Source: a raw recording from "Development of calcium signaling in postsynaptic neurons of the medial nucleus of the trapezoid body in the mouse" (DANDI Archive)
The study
The authors image calcium in neurons of the medial nucleus of the trapezoid body (MNTB), an auditory brainstem relay in which each neuron is driven by a giant glutamatergic synapse, the calyx of Held. Slices come from mice aged one day to three weeks, spanning hearing onset at about day 12, and receive receptor agonists or trains of electrical stimuli.

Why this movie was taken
It is one of many recordings collected to compare transmitter receptors and ages. Here NMDA, agonist of NMDA-type glutamate receptors, was applied to a slice from a female mouse at postnatal day 7; application times and dose are not stored. Left: widefield GCaMP fluorescence (brighter when calcium rises), not corrected for bleaching. Right: dF/F against each pixel's first 40 s, roughly corrected for bleaching, smoothed, background not subtracted; dark grey is no change, black -6.7%, white +20.1%. Motion is not corrected: paired light and dark edges suggest tissue movement, slowly darkening cells may be bleaching, and horizontal bands or uniform shifts may be optical. 100 frames, about 6 s apart (every second raw frame), 0 to 595.1 s; pixels binned 4x4; scale not recorded; the view may be rotated or mirrored.

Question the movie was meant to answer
Does calcium in MNTB cells change during the NMDA recording at this age, and if so when, in which cells and for how long?

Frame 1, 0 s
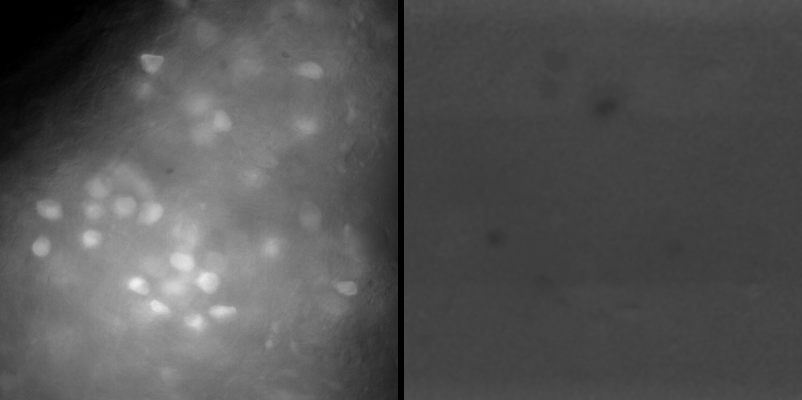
These are probably mostly principal neurons of the MNTB, with rounded somata that the GCaMP reporter picks out in loose clusters against hazy, out-of-focus tissue. From other work, by postnatal day 7 most of these cells are already driven by one calyx of Held, whose glutamate opens fast AMPA receptors and slower, calcium-permeable NMDA receptors. NMDA receptors are plentiful before hearing onset and decline later. Bath agonist bypasses the calyx and asks whether the cells' own receptors can raise calcium, directly or by depolarizing the membrane and opening voltage-gated calcium channels. Magnesium block at rest could limit the response, while pumps, exchangers and internal stores should set how long it lasts.

Right now the population looks quiet: dF/F is nearly flat across the tissue. Differences in raw brightness between somata reflect reporter expression and depth as much as resting calcium, so they do not identify active cells. A few somata, most clearly a blurred one beside a brighter neighbour in the upper field and another within the left cluster, sit below their own 40 s average. Their calcium is probably about to rise within the baseline period, perhaps spontaneously, although small shifts in focus could look similar. No NMDA response can be claimed yet.

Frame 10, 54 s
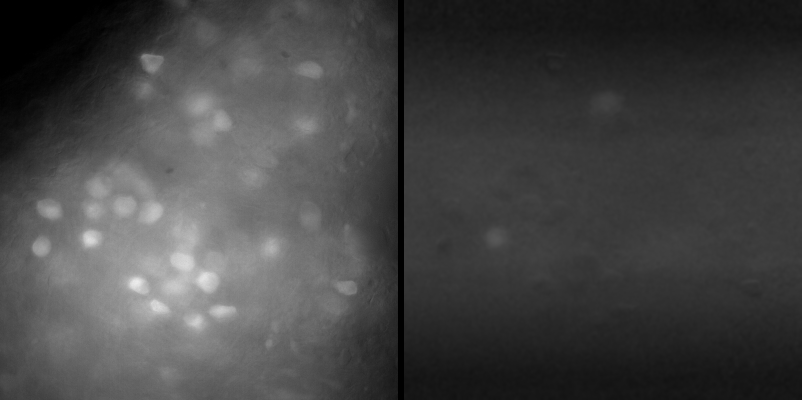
Two neurons are slowly gaining calcium while the rest of the population stays quiet. They are the blurred soma in the upper field and the one in the left cluster that began below their own averages, so this supports the earlier guess that they were about to rise. The upper cell moves above its baseline by about 24 s and then roughly holds. The left-cluster cell follows by about 36 s and is still elevated at 54 s. Each gains only a few percent, and the baseline average hides part of that climb.

The staggered, gradual timing suggests cell-specific changes, perhaps low-rate spontaneous firing, leaky calcium entry or slow store release, rather than a shared NMDA response. Agonist reaching all cells should probably recruit many of them, although uneven access or receptor density cannot be excluded. A local focus change remains possible, but the broad bands of shading are optical. NMDA arrival still cannot be placed.

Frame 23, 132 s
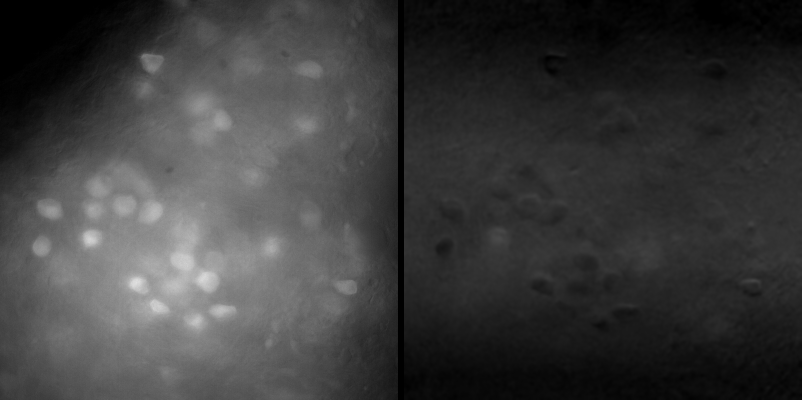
The population still shows no shared NMDA response, and the two early risers now part ways. The upper neuron's calcium signal, already just past its peak, fades gradually through this interval and has lost most of its rise by 132 s, when it barely stands out. The left-cluster neuron stays about 2% above its surroundings throughout, only slightly weaker at 132 s. Such different durations fit cell-specific calcium handling: pumps and exchangers may have cleared a modest load in one cell while slow entry or store release persists in the other. Bleaching and drift in focus could also contribute to either decline.

Most other somata slowly darken, most strongly one at the left edge of the cluster. This is probably reporter bleaching in cells that bleach faster than the surrounding haze, rather than falling calcium, and the paired edges growing around them show tissue drift. A faint, diffuse brightening to the right of the central cluster could be a deeper cell or neuropil, but is too weak to assign. Either NMDA has not arrived or its effect is too small to detect.

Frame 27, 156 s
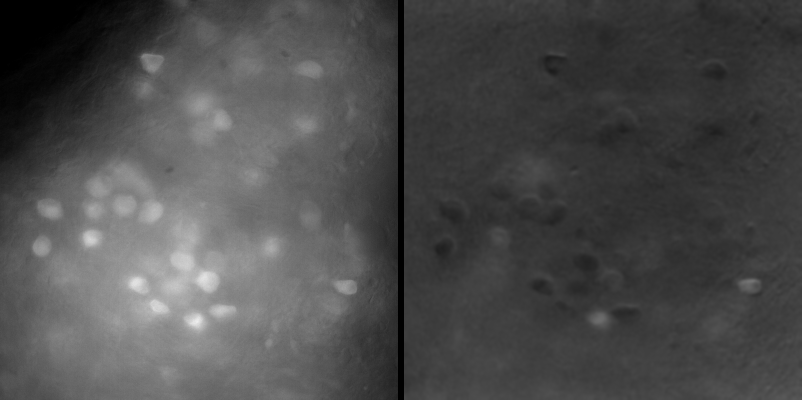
Calcium is now rising in separate neurons and in the tissue between them at nearly the same time, probably the start of the NMDA response. The soma at the bottom of the central cluster and the isolated neuron near the right edge both match their surroundings until about 144 s, lighten at 150 s and are clearly bright at 156 s, in raw fluorescence too. A diffuse glow above the left cluster appears at 156 s, probably from deeper, out-of-focus cells or neuropil, and the lower tissue has begun to brighten by about 1%.

Near-synchronous rises in separated cells fit agonist reaching the tissue, with NMDA receptors admitting calcium directly and depolarization perhaps recruiting voltage-gated channels. Other recordings of this series, with AMPA as well as NMDA, also begin to brighten at about 150 to 170 s, as expected if agonist is added on a common schedule. That makes coincident spontaneous activity less likely, although the application time itself is not recorded. The elongated neighbour of the bottom cell stays dark, so access, receptor density or magnesium block may differ between cells. The early left-cluster riser stays modestly elevated.

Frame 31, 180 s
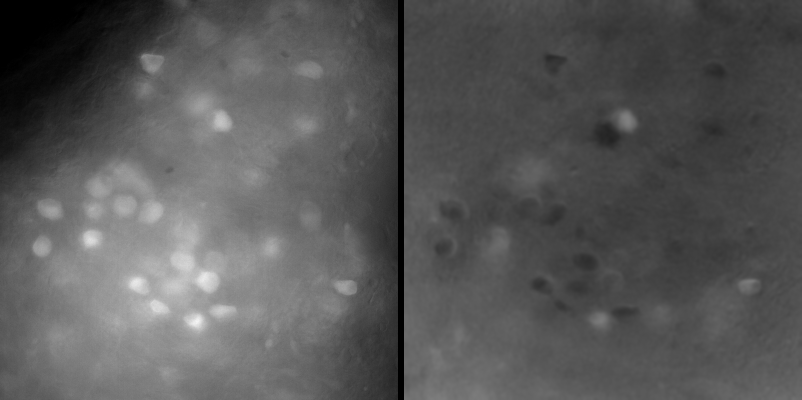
The calcium rise is spreading to more cells and through the tissue between them, so an NMDA response has become more likely. The lower and left tissue has brightened by about 3% and the middle and upper tissue is starting to follow. This advance is too uneven across the slice for a lamp or camera shift, and probably carries calcium from neuropil and out-of-focus cells as agonist moves in.

The sharp-edged neuron of the upper group lightens slightly by 174 s, then brightens abruptly at 180 s in raw fluorescence too. A jump after slow onset could reflect depolarization relieving magnesium block and opening voltage-gated calcium channels. A second blurred soma touching it, not the early upper riser, darkens from 168 s and loses about a third of its fluorescence above local background by 180 s. Calcium may be falling there, but reporter loss through a damaged membrane or movement out of focus could look the same.

The early left-cluster riser strengthens slightly, probably with deeper cells around it, and another diffuse patch emerges beside the bottom pair from 162 s. The bottom and right-edge neurons stay elevated without climbing further, as if entry nearly balances clearance. Many sharp somata remain dark against the brightening tissue.

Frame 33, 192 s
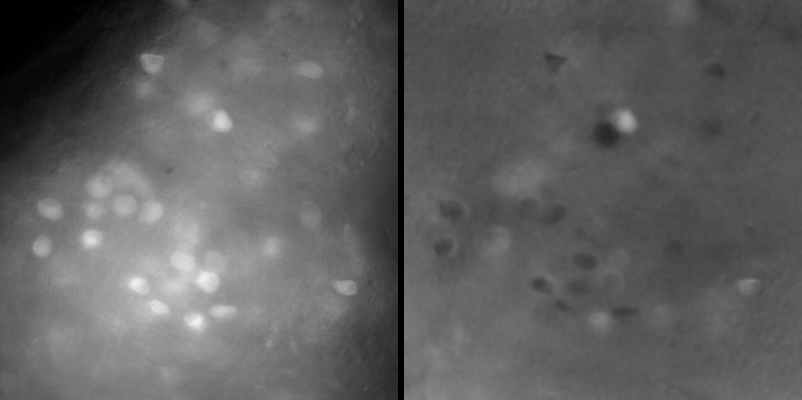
Calcium is still being recruited cell by cell and through the surrounding tissue, while the earliest responders level off. The sharp neuron of the upper group climbs further by 186 s and peaks at about 192 s, so entry and clearance are probably coming into balance after its fast rise. The blurred soma touching it keeps fading and has lost about half of its own fluorescence, a continuing loss rather than a brief fluctuation. An agonist that opens calcium channels should not do this, so reporter leak from a failing cell, or displacement, becomes likelier than a calcium fall.

The glow above the left cluster widens, and a rounded soma there brightens in raw fluorescence, so at least part of this signal comes from cell bodies. A dim soma in the central cluster also starts to lighten, and a diffuse patch appears at the upper edge. The bottom neuron weakens slightly, whereas the right-edge neuron holds and only stands out less as tissue around it brightens.

Such staggered onsets and peaks fit slow NMDA access combined with cell-specific clearance or receptor desensitization. The middle and upper tissue gains about another 1.5%, probably calcium in neuropil and deeper cells. Many sharp somata show no clear rise of their own.

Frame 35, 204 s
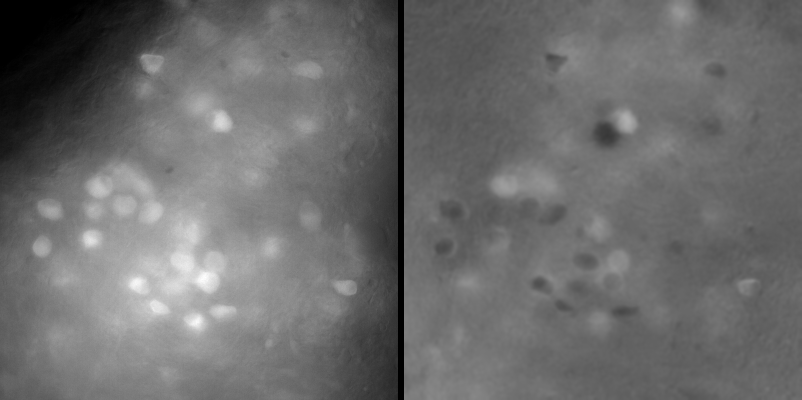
The calcium rise is now recruiting more neurons across the nucleus, which strengthens the case for an NMDA response over isolated spontaneous activity. At the top of the left cluster, the rounded soma separates from the surrounding glow at 198 s and is distinctly brighter by 204 s, in raw fluorescence too, so this signal is at least partly somatic. The dim central-cluster soma fills in over the same two steps. Softer patches appear above it and strengthen at the upper edge, and by 204 s fainter ones emerge left of the central cluster and over a dim soma toward the right. The tissue between cells brightens by about another 2% in the middle and upper field, so neuropil or deeper cells are probably joining.

Many new responders are blurred, probably deeper cells, whereas many sharp somata stay dark. Agonist may be reaching different depths at different times, or the sharp cells may be less responsive. The sharp upper neuron is already recovering: it has lost about a quarter of its rise relative to its surroundings since 192 s, so clearance now exceeds its own entry. The bottom neuron also keeps fading as newer cells rise.

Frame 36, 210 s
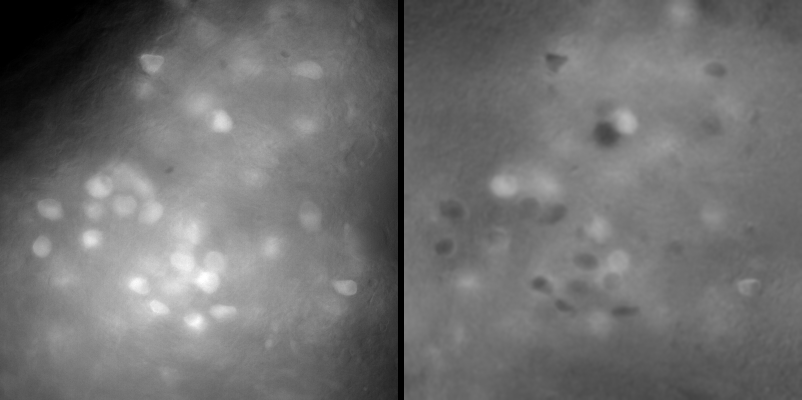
Recruitment continues, most clearly in the dim soma toward the right. Its faint signal at 204 s now fills a rounded, cell-sized area and stands out from its surroundings, so calcium is probably rising in the cell itself. The rounded soma at the top of the left cluster also gains, as do the dim central-cluster soma and the patch above it. The sharp upper neuron, by contrast, continues to lose contrast: the tissue around it gains calcium faster than it does, and its own transient is in decline.

The tissue in the middle of the slice brightens by about another 1%, in step with its rise over the preceding half minute, so this is probably real calcium in neuropil and deeper cells. A flicker across the full width dims the upper and lower margins in this one frame, so the apparent weakening of the upper-edge patch there is optical. A haze emerging in the upper right may be deeper cells. Many sharp somata still show no rise of their own, so the somatic response remains selective even as the tissue signal becomes general.

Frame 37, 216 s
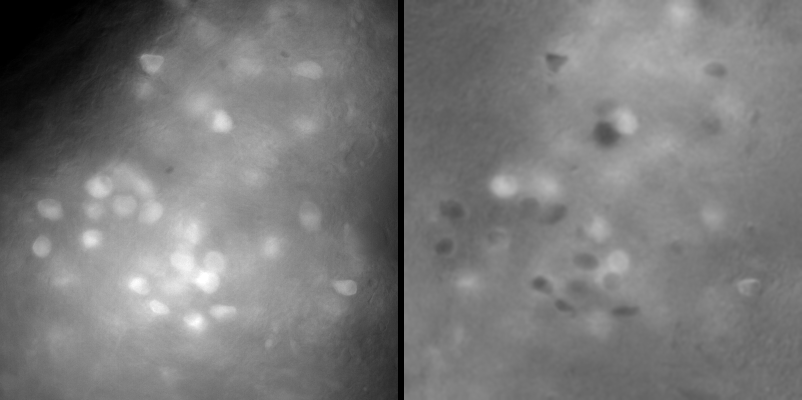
Recruitment goes on without a pause. The rounded soma at the top of the left cluster, the central-cluster soma and the soma toward the right all gain further over their surroundings in this step, in raw fluorescence as well, so calcium entry still outpaces clearance in the later responders. No new discrete cell stands out, but the tissue between cells brightens by about another 1%, as it has done in each recent step.

The sharp upper neuron moves the other way. It remains bright, but it has given up roughly a third of its own rise since 192 s, so its transient is a peak followed by decay rather than a sustained plateau. Entry there is probably falling through receptor or calcium-channel inactivation while pumps and exchangers continue to clear the load.

Part of the lightening of the uppermost tissue is recovery from the previous frame's flicker, which explains the return of the upper-edge patch. The rest is probably calcium in neuropil and deeper cells, because the rise is uneven across the slice. Sharp unresponsive somata lighten with it, probably because out-of-focus light from the tissue lies over them.

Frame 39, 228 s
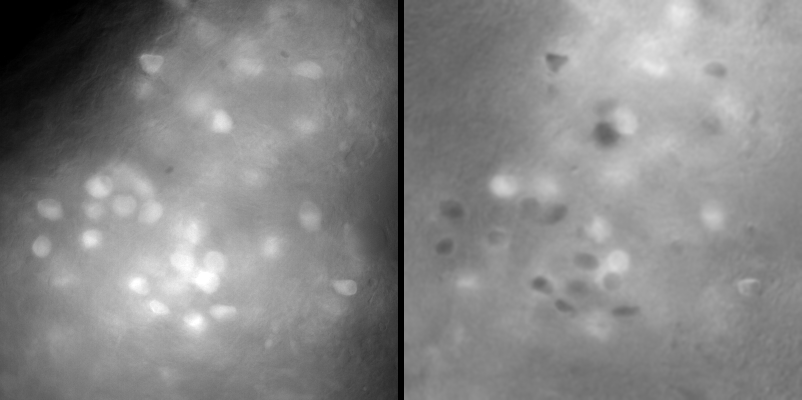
Calcium recruitment is reaching the upper tissue, more than a minute after the first cells responded. A blurred soma in the upper field, between the upper-edge patch and a sharp unresponsive neuron, has been lightening faintly for several frames and becomes distinct at 222 to 228 s, in raw fluorescence too. The soma toward the right also climbs over both steps, so its load is still building about 24 s after it first appeared. These slow climbs suggest that entry through NMDA receptors, perhaps with voltage-gated channels, still outpaces clearance.

The rounded soma at the top of the left cluster and the central-cluster soma are at or near their maxima. The sharp upper neuron has now lost nearly half of its own rise, and stands out less because the tissue around it keeps gaining, by roughly 2 to 3% over this interval. That broad rise is strongest in the upper middle of the slice and is probably calcium in neuropil and deeper cells; the soft patches below the upper group and in the upper right belong to it. The sharp dark somata still show no clear rise of their own.

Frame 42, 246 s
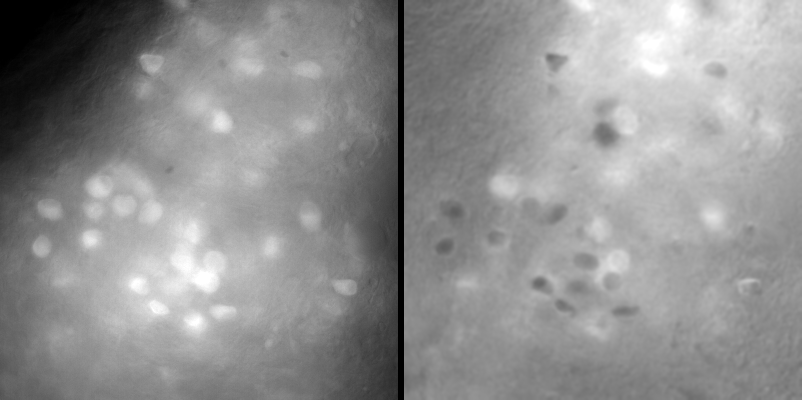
The response is near its widest: calcium in the tissue between cells reaches its maximum from about 240 s, while individual somata begin to recover in the order they were recruited. The blurred upper soma climbs steeply to 240 s and is near the display ceiling by 246 s. The glow above it strengthens and another bright patch appears at the tissue's upper edge, probably deeper somata or neuropil. The soma toward the right peaks at about 240 s and then levels off.

Meanwhile the glow beside the rounded left-cluster soma fades substantially against its surroundings, and that soma, the central responder and the patch left of the central cluster weaken more modestly. Extrusion and uptake may now exceed entry there as receptors desensitize or agonist washes away locally.

The tissue has gained about 12% in the middle of the slice, nearly 20% at its brightest in the upper middle and about 10% or less at the lower and left margins. Such a pattern fits a calcium response of reporter-bearing tissue, not a uniform change of light. Earlier recruitment lower in the tissue and later recruitment above fit uneven NMDA access, though different cell sensitivities could also produce this order. A faint patch near the right edge remains unassigned.

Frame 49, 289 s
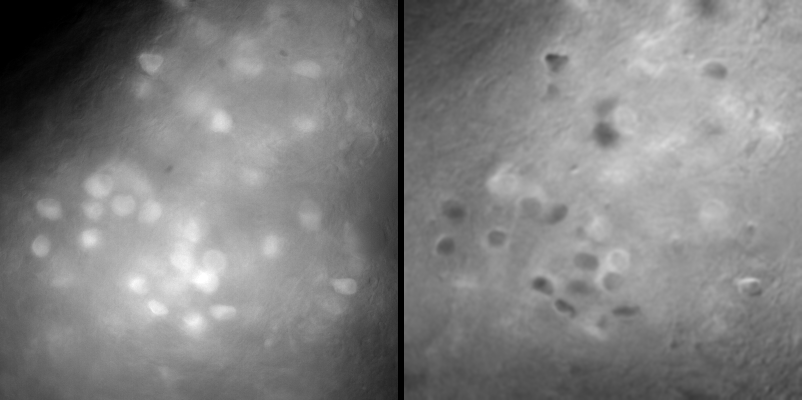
Individual neurons are now recovering, but the tissue as a whole has barely begun to. The diffuse signal between cells stays at its maximum to about 270 s and still keeps roughly nine tenths of its rise at 289 s in the middle of the slice. Against it, the blurred upper soma fades from about 252 s until only a thin, uneven glow remains, and the soma toward the right weakens over the same period. Each loses about half or more of its own rise. Somata whose recovery can be followed stayed above half of their peak for about 60 to 85 s, which suggests that entry is falling while pumps, exchangers and mitochondria clear the load. Agonist washout or receptor desensitization could cause this. A longer-lasting diffuse signal could come from deeper cells that agonist reaches and leaves later, or from processes that clear calcium more slowly.

No new cell clearly joins. The rounded left-cluster soma and the sharp upper neuron also decline. Several responders now look brighter at the rim than in the center, perhaps from residual cytosolic signal around a dimmer nucleus, or from swelling or focus drift. The tissue is drifting steadily by now, so the right-edge patch, now an arc, may be largely displacement. The last frame's darker upper and lower margins are flicker.

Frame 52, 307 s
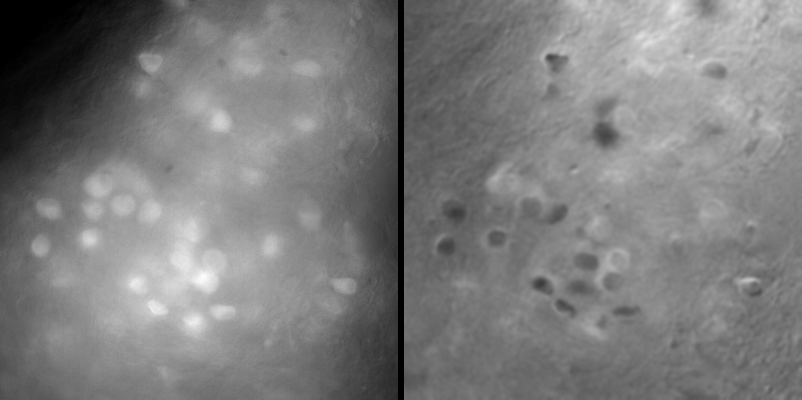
Recovery now becomes visible in the whole tissue. The diffuse calcium signal drops from about nine tenths to about three quarters of its rise within 18 s, so removal by pumps, exchangers and mitochondria exceeds entry across the slice, not only in single cells. The decline is shared: the soma toward the right, the sharp upper neuron and the patch below the upper group lose brightness mostly in step with their surroundings, and the soma toward the right fades only a little further against them, to a faint rim. No new neuron joins.

Recovery of somata is uneven: the rounded left-cluster soma dims only slightly against nearby tissue, and the central-cluster soma keeps a distinct bright rim. Residual cytosolic calcium could explain these rims, but steady tissue drift, slight swelling or a focus change is also plausible. Swelling would fit ion and water entry during NMDA exposure, but is unproven.

The blurred soma beside the sharp upper neuron has kept only about a tenth of its original fluorescence above local background and shows no rebound. Loss on that scale, while its touching neighbour stays in view, is difficult to explain by a calcium dip and fits reporter leaking from a failing cell, or local displacement.

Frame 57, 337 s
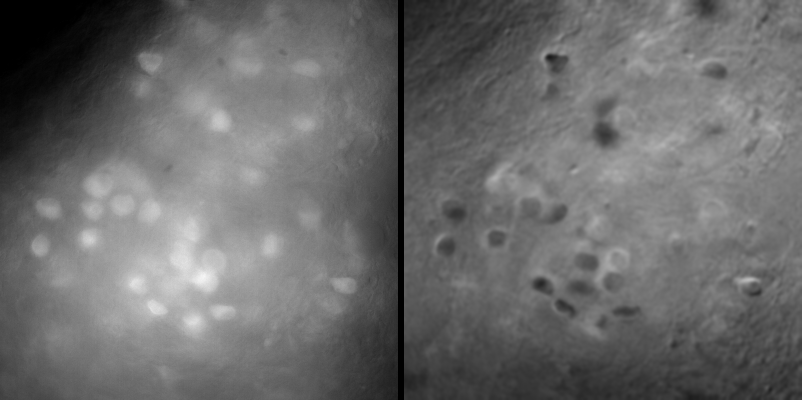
Calcium keeps falling slowly across the nucleus. The diffuse signal in the middle of the slice is still about two thirds of its peak rise at 337 s, having lost less than a tenth over these 30 s, and no neuron joins. The rounded left-cluster soma and the soma toward the right also lose a little more of their own signal, so clearance is incomplete rather than settled. Such a slow tail fits lingering agonist with weak continued entry, or slow release of calcium that mitochondria took up during the peak.

The soma toward the right and the sharp upper neuron remain faint rims, and the central responder keeps a ring. Tissue drift has grown enough to give edges of this kind, so the rims cannot be read as residual calcium alone, although slight swelling or a raised cytosolic level is not excluded.

The sharp unresponsive cells and the soma that lost its fluorescence stay dark. At 337 s the upper and lower margins darken abruptly by about 4%, equally across the full width of the image and in cells and background alike, so this step is optical. It temporarily hides the upper tissue's remaining signal rather than ending it.

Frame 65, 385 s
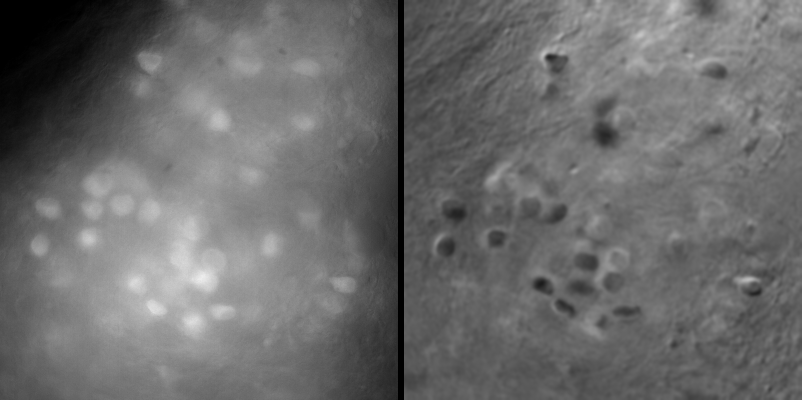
The tissue continues its slow recovery: by 385 s the diffuse calcium signal is down to about half of its peak rise, over two minutes after the maximum. No soma begins a new calcium rise and no former responder rebounds. The soma toward the right is back to about its earlier level relative to its surroundings, and the rounded left-cluster soma still stands above its own but keeps fading. Somata therefore recover faster than the tissue around them. That fits brief entry and efficient pumping in the visible cell bodies, with slower clearance or longer agonist exposure in deeper cells and neuropil, although somatic signals are harder to follow once bleaching and drift accumulate.

The rims of the central responder and the rounded left-cluster soma persist as drift continues, so they probably include displacement. The sharp unresponsive somata deepen slightly against their surroundings, and a soma within the left cluster becomes a little easier to see as dark, consistent with continued bleaching. The abrupt darkening at 337 s reverses by 343 s in cells and background together, which confirms a flicker, and the brighter upper tissue that returns with it is the remaining response.

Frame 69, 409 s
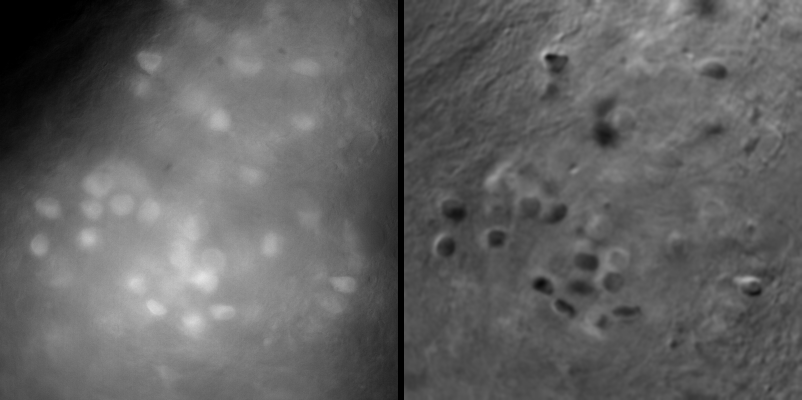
Recovery goes on at the same slow pace: the diffuse calcium signal falls to about two fifths of its peak rise, with no soma starting a new rise and no former responder rebounding. Whatever NMDA receptor drive remains is no longer enough to hold calcium up, through washout, desensitization or both, and clearance continues gradually.

The faint outlines of the sharp upper neuron and the soma toward the right keep their shape, as do the stronger rims of the rounded left-cluster soma and the central responder. Shapes this constant while the tissue's calcium signal falls fit displacement or lasting swelling better than residual calcium, though a small, steady elevation is not excluded.

The sharp dark somata look deeper at 409 s, but the surrounding tissue darkens in the same step. Part of that step is probably optical, added to the gradual decline, rather than calcium leaving every cell at once. The soma that lost its fluorescence beside the sharp upper neuron still shows no recovery.

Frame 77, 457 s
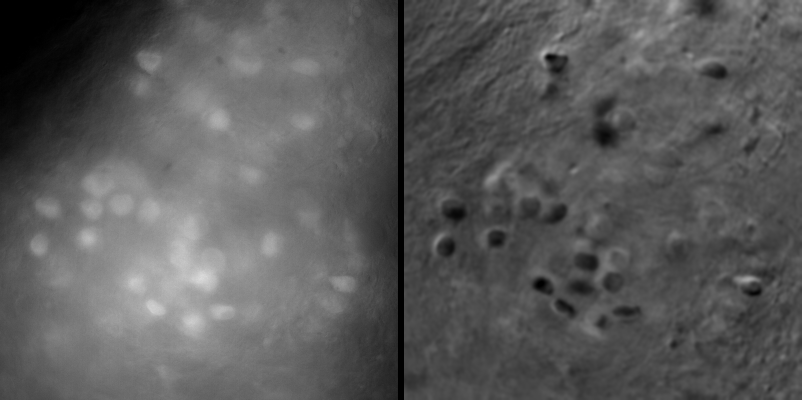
The calcium signal is still declining: over these 48 s the tissue falls to roughly a quarter of its peak rise, while no soma starts a new rise and no former responder rebounds. The fall is slow and general, so it is probably the tail of clearance mixed with some uncorrected bleaching. The last step, in which cells and background darken together, may be partly optical.

The sharp upper neuron and the soma toward the right keep their faint outlines. The rims of the rounded left-cluster soma and the central responder also persist, looking weaker by 457 s mainly because the tissue around them darkens too.

Most cells show no delayed second rise, such as would be expected if the exposure had overwhelmed their calcium clearance, although this does not prove they are unharmed. The blurred soma next to the sharp upper neuron may be an exception: its fluorescence, lost soon after the response began, has not returned, as expected if it leaked its reporter. Displacement out of focus would look the same.

